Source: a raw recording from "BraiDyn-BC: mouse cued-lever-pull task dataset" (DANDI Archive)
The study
The dataset pairs wide-field calcium imaging of mouse dorsal cortex with behavioural measurements over 15 training sessions. Water-restricted, head-fixed mice learn to pull a lever with the right forelimb within 1 s of a tone and hold it for a water drop.

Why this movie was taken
It is one recording of many, collected to relate cortex-wide activity to movement and learning; it was not chosen for its content. Awake female VG1-GC#73 (VGluT1-Cre::Ai162, 119 days), training day 5. GCaMP6s in excitatory neurons reports population calcium through the intact skull, not single cells. Left panel: blue-excited fluorescence, fixed contrast. Right panel: blue minus violet dF/F (brighter = more active; black -5.1%, white +27.8%) against each pixel's 25th percentile in the clip; some vessel signal may remain. Olfactory bulbs top, visual cortex bottom, left hemisphere left. 199 frames, 0-59.4 s, about 0.3 s each (9 raw frames averaged), so faster events blur; scale not recorded. Tones (0.2 s): successful pull 41.6 s (water 41.9 s); too-short pull 3.9, 7.9, 12.7, 21.9, 28.3, 33.6, 37.7, 48.4, 52.4 s; missed 16.9, 56.7 s. Pulls outside these trials include 24.3 and 30.1-30.3 s; longest pull 42.3-44.7 s, with licking 42.0-44.4 s.

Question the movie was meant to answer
Does cortical activity change around tones, pulls, licking and water, and if so where, when, and does it differ between trial outcomes?

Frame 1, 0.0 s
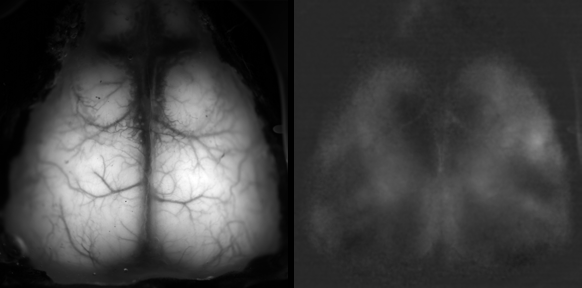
The excitatory neurons of the mouse dorsal cortex are the system here. When they fire, calcium enters and GCaMP6s brightens, so each spot sums many cell bodies, dendrites and axons, probably weighted toward upper layers. Behind the olfactory bulbs lie the frontal motor areas, then somatosensory cortex laterally, retrosplenial cortex along the midline and visual cortex at the back. These areas exchange signals through corticocortical, callosal and thalamic loops. The left hemisphere should carry most of the forelimb command, because motor output to the right forelimb largely crosses. The experiment asks how this network responds as a thirsty mouse, five sessions into training, hears tones, pulls and sometimes drinks.

The cortex is already active almost 4 s before the first tone. Signal is modestly raised in lateral frontal and somatosensory cortex of both hemispheres and in retrosplenial cortex, while medial frontal cortex stays near baseline. The strongest population is a patch in right lateral cortex, probably whisker or orofacial somatosensory cortex, with a weaker counterpart on the left. Spontaneous whisking or facial movement could drive it, though a single frame cannot separate that from internally generated activity. The thin midline streaks follow vessels and probably reflect incompletely corrected blood signal.

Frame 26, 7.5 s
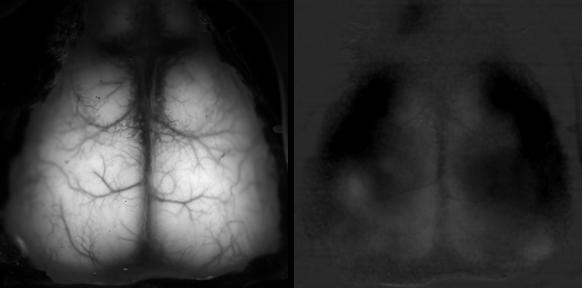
The cortex swings through a full cycle of quiet and near-global activation before any tone, then responds moderately to the first trial. By 1.8 s frontal and central cortex are deeply suppressed. Medial frontal, retrosplenial and visual cortex rise by 2.4 s while left lateral somatosensory cortex stays low, and by 3.0 s nearly all of cortex is active, averaging about 10% above baseline. No tone, pull or lick is recorded then and body movement is below the session average, so an internal state change or unmeasured facial movement is plausible. By 3.6 s only paired frontal spots and both lateral sensory areas remain.

Around the 3.9 s tone the mouse makes a too-short pull and licks until 4.6 s. By 5.1 s lateral frontal cortex is active on both sides and limb somatosensory cortex is stronger on the left, with part of this persisting at 6.3 s. That bias fits motor output to and feedback from the right forelimb, but this response averages only 6%, less than the spontaneous swing, so one trial is weak evidence.

At 7.5 s, just before the next tone, both lateral frontal strips are well below baseline, probably from reduced firing, perhaps with uncorrected blood-volume change.

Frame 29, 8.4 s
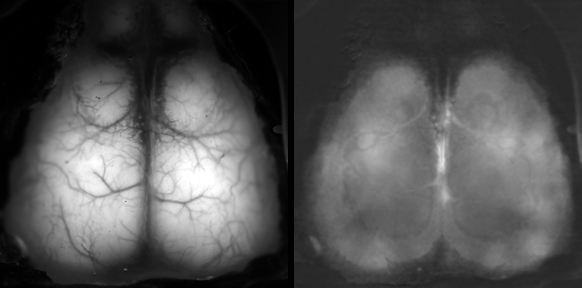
The cortex switches within about 0.6 s from lateral frontal suppression to near-global activation around the 7.9 s tone, when the mouse pulls at 8.0 s, licks until 8.5 s and pulls again at 8.4-8.6 s. The frontal dip is already easing at 7.8 s, so some recovery may precede the tone. By 8.1 s frontal and posterior cortex rise in both hemispheres while the central parietal and somatosensory territory lags. By 8.4 s that territory has risen too, with paired foci probably in limb somatosensory cortex. Compact spots at their front and lateral end, where forelimb cortex should lie, are the brightest part.

The order fits arousal and motor recruitment followed by sensory feedback, but tone, pull and licking overlap too closely to separate. The left focus is a little broader, yet activation is largely bilateral, so the left bias suggested after the first pull is not clearly repeated. Posture, whisking and arousal probably add to the forelimb signal.

The midline sinus and its tributaries also brighten sharply, which suggests incomplete blood correction or tissue movement; part of the diffuse rise may therefore not be neuronal.

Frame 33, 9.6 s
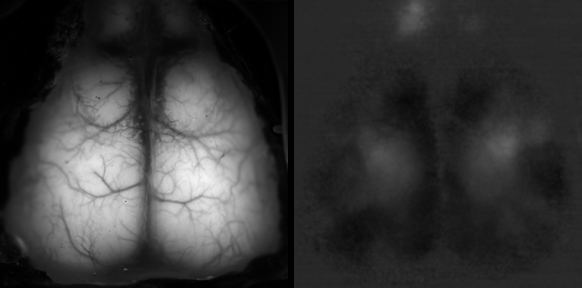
The cortex-wide activation collapses and leaves limb somatosensory cortex as the last active territory. The paired limb foci strengthen to a peak near 8.7 s, just after the second pull and the last lick. Medial frontal, retrosplenial and visual signal then falls first, lateral frontal cortex holds until about 9.0 s and follows, and by 9.6 s mainly the limb foci remain. Sustained feedback from limbs and posture could keep them firing, although slow GCaMP6s decay after a larger peak would also make them last longest. The remaining activity is brighter on the right in the compact forward spot, probably forelimb cortex, and even in the larger foci, weakening a simple left-hemisphere forelimb account.

Medial frontal and posterior cortex drop below baseline within about 0.9 s of the peak. Reported GCaMP6s half-decay times of roughly 0.4-0.6 s in transgenic mice [PMC4177405] could nearly account for that if firing stopped abruptly, with blood inflow adding. The sinus brightening nearly vanishes between 8.7 and 9.0 s, supporting a movement or blood component.

The olfactory bulbs, especially the left, brighten about 0.6 s behind the limb foci. Mitral and tufted cells driven by sniffing during the movement are a plausible source, but breathing was not measured here.

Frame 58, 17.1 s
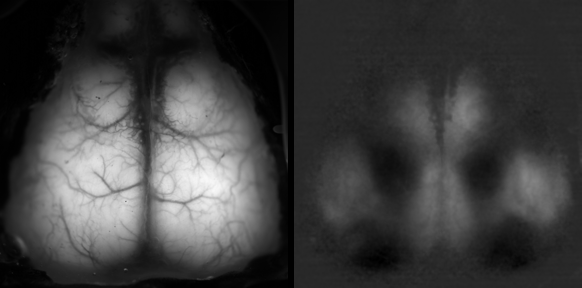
The cortex falls into repeated troughs, responds little to a tone trial, then reorganises into a medial network plus lateral sensory cortex while limb territory goes quiet. At 10.8 s suppression is broad and deeper on the left, with retrosplenial cortex spared. At 12.6 s, as the tone begins, nearly all of cortex is below baseline. About 0.5 s after the 12.7 s tone and its too-short pull, lateral frontal, right limb and visual areas rise only weakly, far less than after the previous pull. No lick contact accompanies this pull, unlike the two before it, so less orofacial and body movement could explain the small response.

A larger bilateral rise at 15.3-15.6 s, strongest in right visual and limb cortex, follows no tone, pull or lick, so spontaneous activity exceeds that trial's response.

By 17.1 s, just after the tone that will be missed, medial frontal, retrosplenial and probably whisker cortex are active on both sides, while limb somatosensory and visual cortex are below baseline. Body movement is low, which fits an unengaged forelimb, and whisking could drive the lateral patches. But a similar frontal-whisker pattern with limb suppression occurred at 14.7 s without a tone, so it does not establish why the mouse missed.

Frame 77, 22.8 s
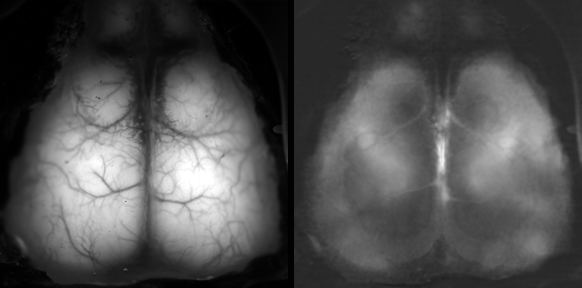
The excitatory network stays quiet through the missed trial, then is recruited broadly around the next tone as the mouse pulls and licks. By 18.0 s frontal and central cortex have dropped to or below baseline, and most of cortex remains low at 18.9 s and lower still at 19.2 s. No global activation follows the miss, which fits the absence of both pulls and licks. A modest rise strongest in visual cortex at 20.1 s, then weak medial frontal and lateral sensory patterns, come and go, probably as spontaneous activity or small movements.

Near the 21.9 s tone lateral frontal cortex is again suppressed, more on the right. Activity is already broad by 22.2 s, and by 22.8 s lateral frontal cortex is strong on both sides together with limb somatosensory cortex, while medial frontal and parietal territory rises less. This repeats the switch around 7.9 s, when the mouse also licked and pulled twice. The weak 12.7 s response had a pull but no licks, so orofacial and body movement probably matter more than a short pull alone. The sinus, tributaries and implant edge also brighten, so tissue movement or blood probably inflates the diffuse component.

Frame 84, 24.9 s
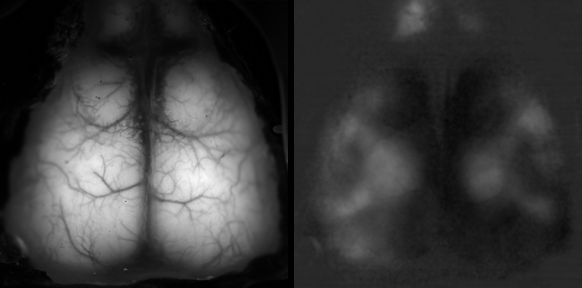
The limb somatosensory populations again outlast the cortex-wide activation, repeating the sequence after the 7.9 s trial. The paired foci peak at 23.4 s, about 0.3 s after a second pull and the end of licking, just as the sinus brightening collapses, so this focal peak is more convincingly neuronal than the diffuse rise before it. Body movement is well above the session average here, so feedback from limbs and posture is a likely driver. The large left focus is only slightly stronger than the right, and the compact spots ahead of them are slightly stronger on the right, so no consistent right-forelimb bias appears.

At 24.3 s, coincident with an uncued pull, paired frontal spots and both lateral, probably whisker or orofacial, areas jump together by about 10% and largely fade within 0.6 s. The limb foci gain nothing visible, and no global activation follows. This sharp transient is much larger than the medial frontal and whisker states seen earlier, so it probably belongs to the pull and the facial or whisker movement that goes with it.

By 24.9 s medial frontal and midline cortex fall below baseline while the left olfactory bulb, which peaked about a second after the limb foci, stays bright.

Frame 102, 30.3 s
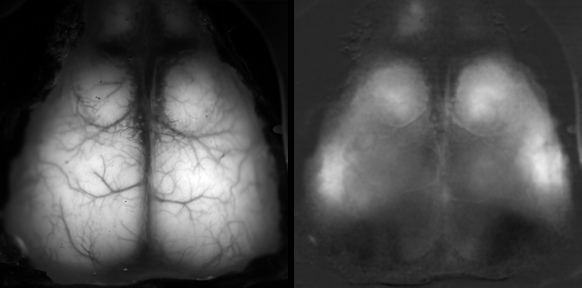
Excitatory cortex goes through two different activations after the tone: first lateral frontal and limb populations, then frontal and probably whisker or orofacial populations. Before it, a diffuse rise led by limb cortex builds from 26.1 s and peaks near 26.7 s, with a single lick contact at 26.6 s but no tone or pull. It fades by 27.6 s, leaving visual cortex well below baseline. Around the 28.3 s tone, central cortex is low.

The mouse licks at 28.5 s and makes a too-short pull at 28.6 s, and by 28.8 s activity is broad. By 29.4 s both lateral frontal strips and limb foci are active, consistent with motor recruitment and limb feedback, while lateral whisker territory is low. In the frame spanning the start of the uncued pulls, 30.0-30.3 s, the frontal patches and that lateral territory jump together, and by the next frame they are the brightest cortex, while limb foci are weak and visual cortex is low. The pattern closely matches the 24.3 s pull, linking it to uncued pulling together with facial or whisker movement, though the face was not filmed here. Vessel edges brighten only after the pattern is established, so movement or blood cannot readily explain it.

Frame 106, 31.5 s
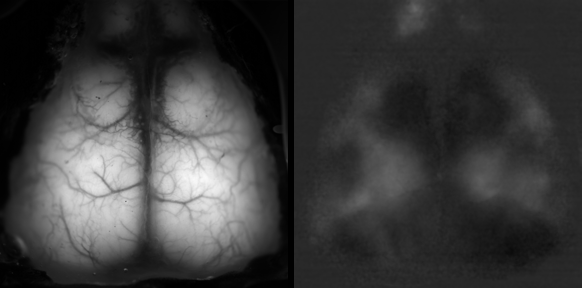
The cortex hands its activity from frontal and probably whisker populations to limb somatosensory cortex within about 0.3 s of the uncued pulls, then quiets. By 30.6 s the frontal patches have fallen to less than half and lateral whisker territory has dimmed, while the paired limb foci, weak at 30.3 s, have roughly doubled on both sides and visual cortex has recovered toward baseline. This is renewed limb activation rather than lingering calcium from the tone trial. Feedback from the pulls, lever release or a change of posture could drive it. The uncued pull at 24.3 s gave no such rise, but limb cortex was already active then and that pull was briefer.

The frontal fall is steep, yet GCaMP6s half-decay times near 0.4 s are reported in transgenic mice [PMC4177405], so an abrupt stop in firing could account for most of it without invoking movement or blood.

The limb foci stay strong at 30.9 s and then fade. By 31.5 s medial frontal and visual cortex are below baseline. The left olfactory bulb peaks at 30.9 s, just behind the limb foci, and stays bright longer, as after earlier activations.

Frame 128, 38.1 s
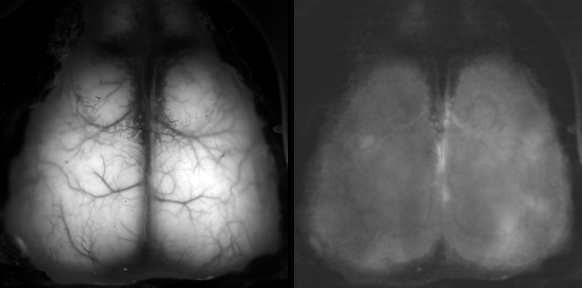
The excitatory network goes through two tone trials with the same too-short outcome but different patterns. Recruitment starts before the first tone: lateral frontal strips, limb foci and a compact left spot ahead of them are already strong at 33.0-33.3 s, with no listed pull or lick, and have eased by 33.6 s as the tone sounds. They rise again by 34.2 s, after the lick at 33.8 s and pull at 33.9 s, with the sinus brightening too, so this trial adds little to ongoing activity. By 34.8 s the strips have faded, leaving moderate limb foci and patches of posterior cortex.

Lateral somatosensory cortex then falls well below baseline at 36.0 s, most deeply on the left, yet by 36.6-36.9 s a weak rise spans both hemispheres, ahead of the 37.7 s tone. By 38.1 s, just after the tone, pull and a lick contact, near-global activation appears, strongest in right posterior-lateral cortex, with no dominant limb foci. That posterior patch was already bright in the frame at the pull, before the global rise. Arousal plus movement could recruit cortex this broadly, but the bright sinus and implant edge suggest that movement or blood inflates it.

The left olfactory bulb is low at 32.7 and 36.0 s, when limb activity has been weak for a second or more.

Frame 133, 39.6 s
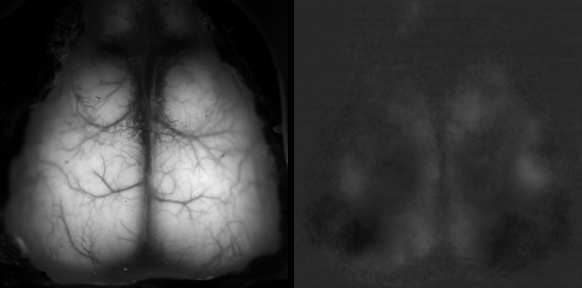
The limb somatosensory populations emerge from the global activation on both sides, so this too-short trial joins the sequence seen after the 7.9 and 21.9 s tones. The foci appear by 38.4 s and remain strong at 38.7 s, about 1 s after the tone, while the sinus brightening collapses; limb feedback explains this better than brain movement or blood alone. A compact spot in front of and lateral to each larger focus is as bright as the focus itself. It is more sharply bounded on the left but at least as strong on the right. From its position it is probably forelimb cortex, with the larger focus hindlimb or trunk. Bilateral signal does not require both forelimbs to move, because one-sided limb stimulation also evokes a secondary response in the other hemisphere [PMC6814845].

Activity falls steeply by 39.3 s, leaving posterior-lateral cortex, probably including visual areas, below baseline. By 39.6 s, medial frontal, retrosplenial and probable whisker populations have risen modestly while limb cortex is quiet. With no tone or listed pull then, spontaneous activity or whisking is plausible.

The left olfactory bulb brightens with the limb foci by 38.4 s and fades after them, so it tracks this activation rather than cortical quieting.

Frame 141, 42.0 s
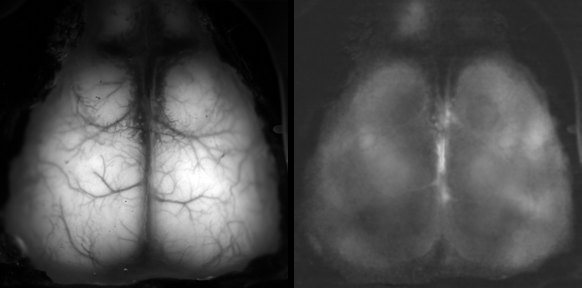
The cortex passes from a visual event, through a medial-whisker state, into broad activation around the rewarded trial. By 39.9 s, visual populations that were below baseline are active on both sides. By 40.5 s the right is far stronger, with a separate, more medial focus, while lateral frontal and limb cortex are deeply suppressed. Linked retinotopic sites in primary and higher visual areas could produce paired foci; an eye movement, an unlisted visual input or spontaneous activity could be the trigger.

Medial frontal, retrosplenial and probable whisker cortex strengthen by 41.1 s as visual activity fades. By 41.7 s, just after the tone, this pattern has given way to a modest, nearly even rise.

At 42.0 s, as water arrives and licking begins, lateral frontal and limb cortex brighten, including the compact left spot seen at 38.1 s. Movement, arousal and orofacial activity probably contribute, but the bright sinus again warns of artefact. So far, this early activation resembles that of too-short pulls, with no clear reward-specific pattern.

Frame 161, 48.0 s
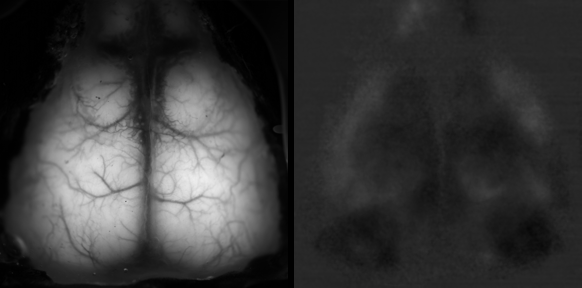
The limb somatosensory populations stay active for more than 3 s in the rewarded trial, far longer than after the too-short pulls so far. By 42.9 s the larger paired foci, probably hindlimb or trunk cortex, have overtaken the compact forelimb spots and are intense while the sinus dims, supporting a neuronal source. They remain strong at 44.1 s, through the hold and licking, as lateral frontal signal falls, so feedback from limbs and posture explains the pattern better than a sustained frontal command. Body movement from 42 to 46 s is the highest of the clip, at over twice the session average.

At 45.0-45.3 s, just after licking and the pull end, the foci are at their brightest and lateral frontal cortex has risen again, giving the strongest cortex-wide average so far. Lingering calcium cannot explain that renewed rise; lever release or a change of posture probably adds firing, and the sinus brightens too. Reward may contribute, but hold duration, licking and movement confound it.

The compact spots are active on both sides throughout. The foci fade by 46.8 s, rebound briefly at 47.1 s with a lick contact, and by 48.0 s limb and medial cortex are back at or just below baseline and visual cortex is low, probably reflecting reduced firing plus some uncorrected blood signal.

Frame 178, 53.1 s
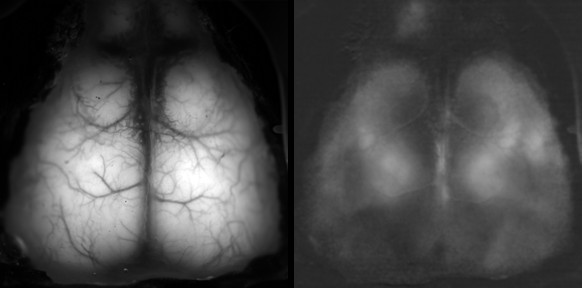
The excitatory network responds weakly to one too-short pull, switches to a whisker-visual state, then responds strongly to the next. At 48.9 s, 0.5 s after the tone, lateral frontal and limb cortex are modestly active on both sides while visual cortex stays low, and this has gone by 49.8 s. Limb cortex was about as active just before the tone, so the pull added little; like the weak 12.7 s trial, it had no lick contact.

By 51.3 s, with no tone or listed pull, paired medial frontal patches, probable whisker cortex, and retrosplenial and visual cortex are active while limb cortex falls well below baseline. Body movement is low, so whisking or arousal with still limbs could separate these populations; inhibition of limb cortex is possible but not measured.

This pattern has collapsed by 52.2 s. The next tone brings a pull at 52.6 s and a lick at 52.7 s, and by 53.1 s limb foci, the compact forelimb spots ahead of them and lateral frontal cortex are strongly active on both sides, though the bright sinus again suggests some artefact. Frontal cortex was near baseline just before this tone, so deep frontal suppression is not needed for a strong response.

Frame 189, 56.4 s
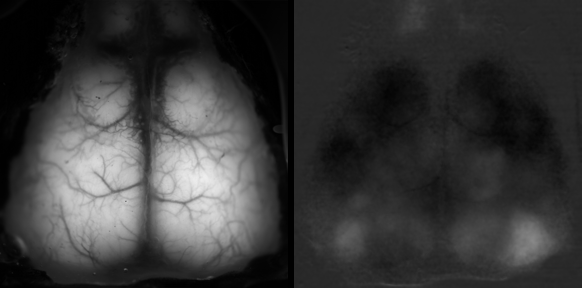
The limb somatosensory populations stay active for nearly 3 s after this too-short pull, with a second surge long after the tone. By 53.7 s the sinus brightening has gone while the limb foci and lateral frontal strips persist, so most of this focal activity is probably neuronal. A band in left posterior-lateral cortex, probably somatosensory, joins them with only a weak right counterpart; one-sided body or whisker contact could explain it. At 54.6-55.2 s both limb foci and the paired spots ahead of them intensify, and right visual cortex rises strongly with them. Lingering calcium cannot explain that rise. No pull or lick is recorded then but body movement is above average, so a further movement or change of posture is likely. Prolonged limb activity is therefore not specific to reward or a long hold.

The limb foci weaken by 55.8 s while right visual cortex stays active. By 56.4 s frontal and lateral somatosensory cortex are deeply suppressed and paired visual foci remain, more strongly on the right. This resembles the state at 40.5 s before the rewarded trial, yet here it precedes the tone that will be missed, so it does not by itself predict outcome.

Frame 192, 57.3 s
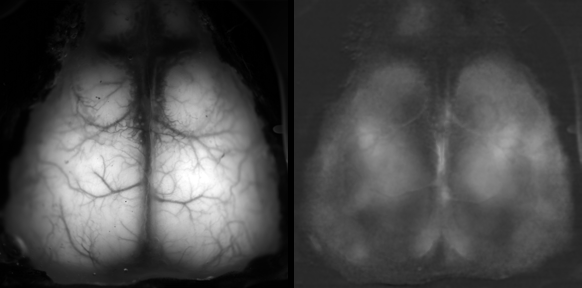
The excitatory network is recruited broadly after the tone even though this trial is a miss, and the mouse is licking: lick contacts run from 56.8 to 57.4 s without a registered pull. Cortex-wide activation therefore does not require a pull. At 56.7 s, around the tone, the lateral visual foci fade and medial posterior populations, probably medial visual and retrosplenial cortex, rise on both sides while frontal and left lateral cortex remain suppressed. By 57.0 s that suppression has lifted, and by 57.3 s the paired limb foci, the compact spots ahead of them and lateral frontal cortex are clearly active, with medial frontal territory lagging.

Licking in response to the tone, with the jaw, forelimb and body movements that go with it, is the likeliest driver, although the sound, arousal or a forelimb movement too small to register could add. The bright sinus and implant edge again suggest that tissue movement or blood inflates the diffuse part. The quiet 16.9 s miss had no lick contacts, so the two misses differ in what the mouse did as well as in cortical activity, and limb activation after other tones need not reflect the pull itself.

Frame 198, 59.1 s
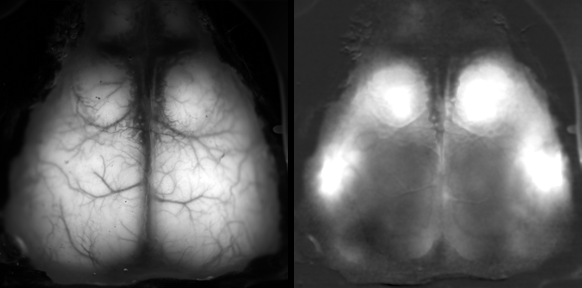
The excitatory network lets its post-miss limb activation die away, then switches into an intense frontal and lateral sensory state as the mouse makes an uncued pull. The limb foci outlast the fading sinus through 57.9 s, so part of that activation was probably neuronal, but they vanish by 58.5 s without a second surge. The left olfactory bulb peaks meanwhile, about 0.6 s behind them, then fades.

In the frame spanning 58.8-59.1 s, which includes the start of a pull at 58.9 s, paired frontal patches and lateral, probably whisker or orofacial, cortex rise together while central limb territory falls below baseline. By 59.1 s these patches reach the display ceiling on both sides, the strongest focal activation of the clip, as the pull ends and the tongue contacts the lick sensor at 59.2 s. All three uncued pulling episodes, at 24.3, 30.1 and 58.9 s, bring this pattern, and no other moment produces a comparable jump. The patches probably combine secondary motor areas for self-initiated pulling and licking with facial or whisker sensory input, which cannot be separated here.

Sharp vessel edges at 59.1 s suggest that movement or blood adds signal. Yet the pattern was clear at 58.8 s while the sinus was dark, favouring a neuronal origin.

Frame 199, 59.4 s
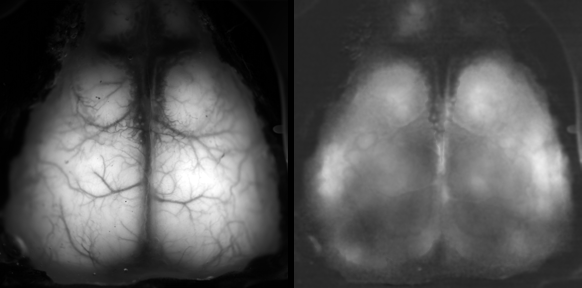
The frontal and probable whisker populations drop steeply from their peak within 0.3 s of the uncued pull ending at 59.2 s, while limb somatosensory cortex continues to recover. The frontal patches fall from the display ceiling to a moderate level. Lateral sensory cortex also dims but stays among the brightest, as continuing facial input during the lick at 59.2 s could explain. Limb activity, absent at 58.8 s, has returned in two steps on both sides, with a discrete focus in the larger right area and signal in the compact forelimb spots. This resembles the handoff at 30.3-30.6 s, which also followed an uncued pull, so limb feedback or lever release after the pull is a plausible cause.

The blue-excited frontal signal roughly halves in 0.3 s. GCaMP6s half-decay times near 0.4 s are reported in transgenic mice [PMC4177405], so an abrupt end to firing could produce most of this fall, although the softening vessel edges leave room for some movement or blood contribution. The midline sinus stays bright, making the diffuse central rise uncertain, though less so the discrete right focus. The left olfactory bulb brightens again, possibly with sniffing. The clip ends before the limb response can be followed.

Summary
Excitatory neurons across mouse dorsal cortex work as linked sensory, motor and association populations, largely in step across the hemispheres, and they shift between a few recurring patterns. In one, medial frontal, retrosplenial and probable whisker cortex are active while limb somatosensory cortex is quiet and the body moves little (17.1, 41.1, 51.3 s). Another is broad activation around tones when the mouse licks, from which paired limb foci often emerge and outlast the rest (8.4-9.6, 22.8-23.4, 38.1-38.7, 53.1-55.2 s). Compact, probably forelimb, spots are often bright early; larger foci, probably hindlimb or trunk, dominate sustained episodes. Limb signal follows body movement closely (r about 0.9 in 2 s averages), so movement and postural feedback probably drive it. A third pattern joins frontal and lateral, probably whisker or orofacial, cortex. It appears at all three uncued pulling episodes (24.3, 30.0-30.3, 58.8-59.1 s) and is strongest at 59.1 s. Near-global activation also occurs without any recorded event (3.0 s). Sinus and vessel brightening shows that movement or blood inflates some diffuse rises.

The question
Yes, activity changes around tones, pulls and licks, mainly in lateral frontal and limb somatosensory cortex on both sides within about 0.3-1.5 s (8.4, 23.4, 29.4, 38.7, 53.1 s), but the size does not follow outcome. It follows whether the mouse licked. In the 1.5 s after the tone, cortex-wide signal peaks at only 1.6-2.6% in the three trials without lick contacts (too-short pulls at 12.7 and 48.4 s, miss at 16.9 s) and at 6-11% in the nine with them, including the miss at 56.7 s. Licking comes with body movement, so it need not be the cause. The single success gave the longest limb activity (42.0-45.9 s), but water, licking, hold and the most movement of the clip overlap, and a too-short pull also lasted nearly 3 s. In a later session of this mouse the limb foci fall from 24% to 3% between lick bouts while the lever stays pulled, so the hold alone does not sustain them. No reward-specific pattern or learning effect can be established.

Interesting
1. Uncued pulls recruit frontal plus lateral sensory cortex, a pattern absent after cued pulls. Self-initiated movement may engage secondary motor areas more strongly, or these pulls may come with facial movement. The match is strong within this clip but rests on three episodes, and in a later session the largest similar jump had no pull nearby. Face video and many uncued pulls would test it.

2. Paired visual foci, stronger on the right, arise without tones while frontal cortex is suppressed (40.5, 56.4 s). Eye movements, unlisted visual input or spontaneous activity could cause them. Confidence is moderate, since it rests on two episodes. Pupil and eye tracking, retinotopic mapping and recording in darkness would separate these.

3. The left olfactory bulb follows limb activation by about 0.3 s (r = 0.84), which is why it often still glows as cortex quiets; the same lag appears in two later sessions. Sniffing during movement could drive mitral and tufted cells. The right bulb fluctuates only a third as much here but nearly as much as the left in later sessions, so unequal airflow or changing optical access could explain the asymmetry. Nasal airflow recording, blocking one nostril and checking violet-channel signals would test it.

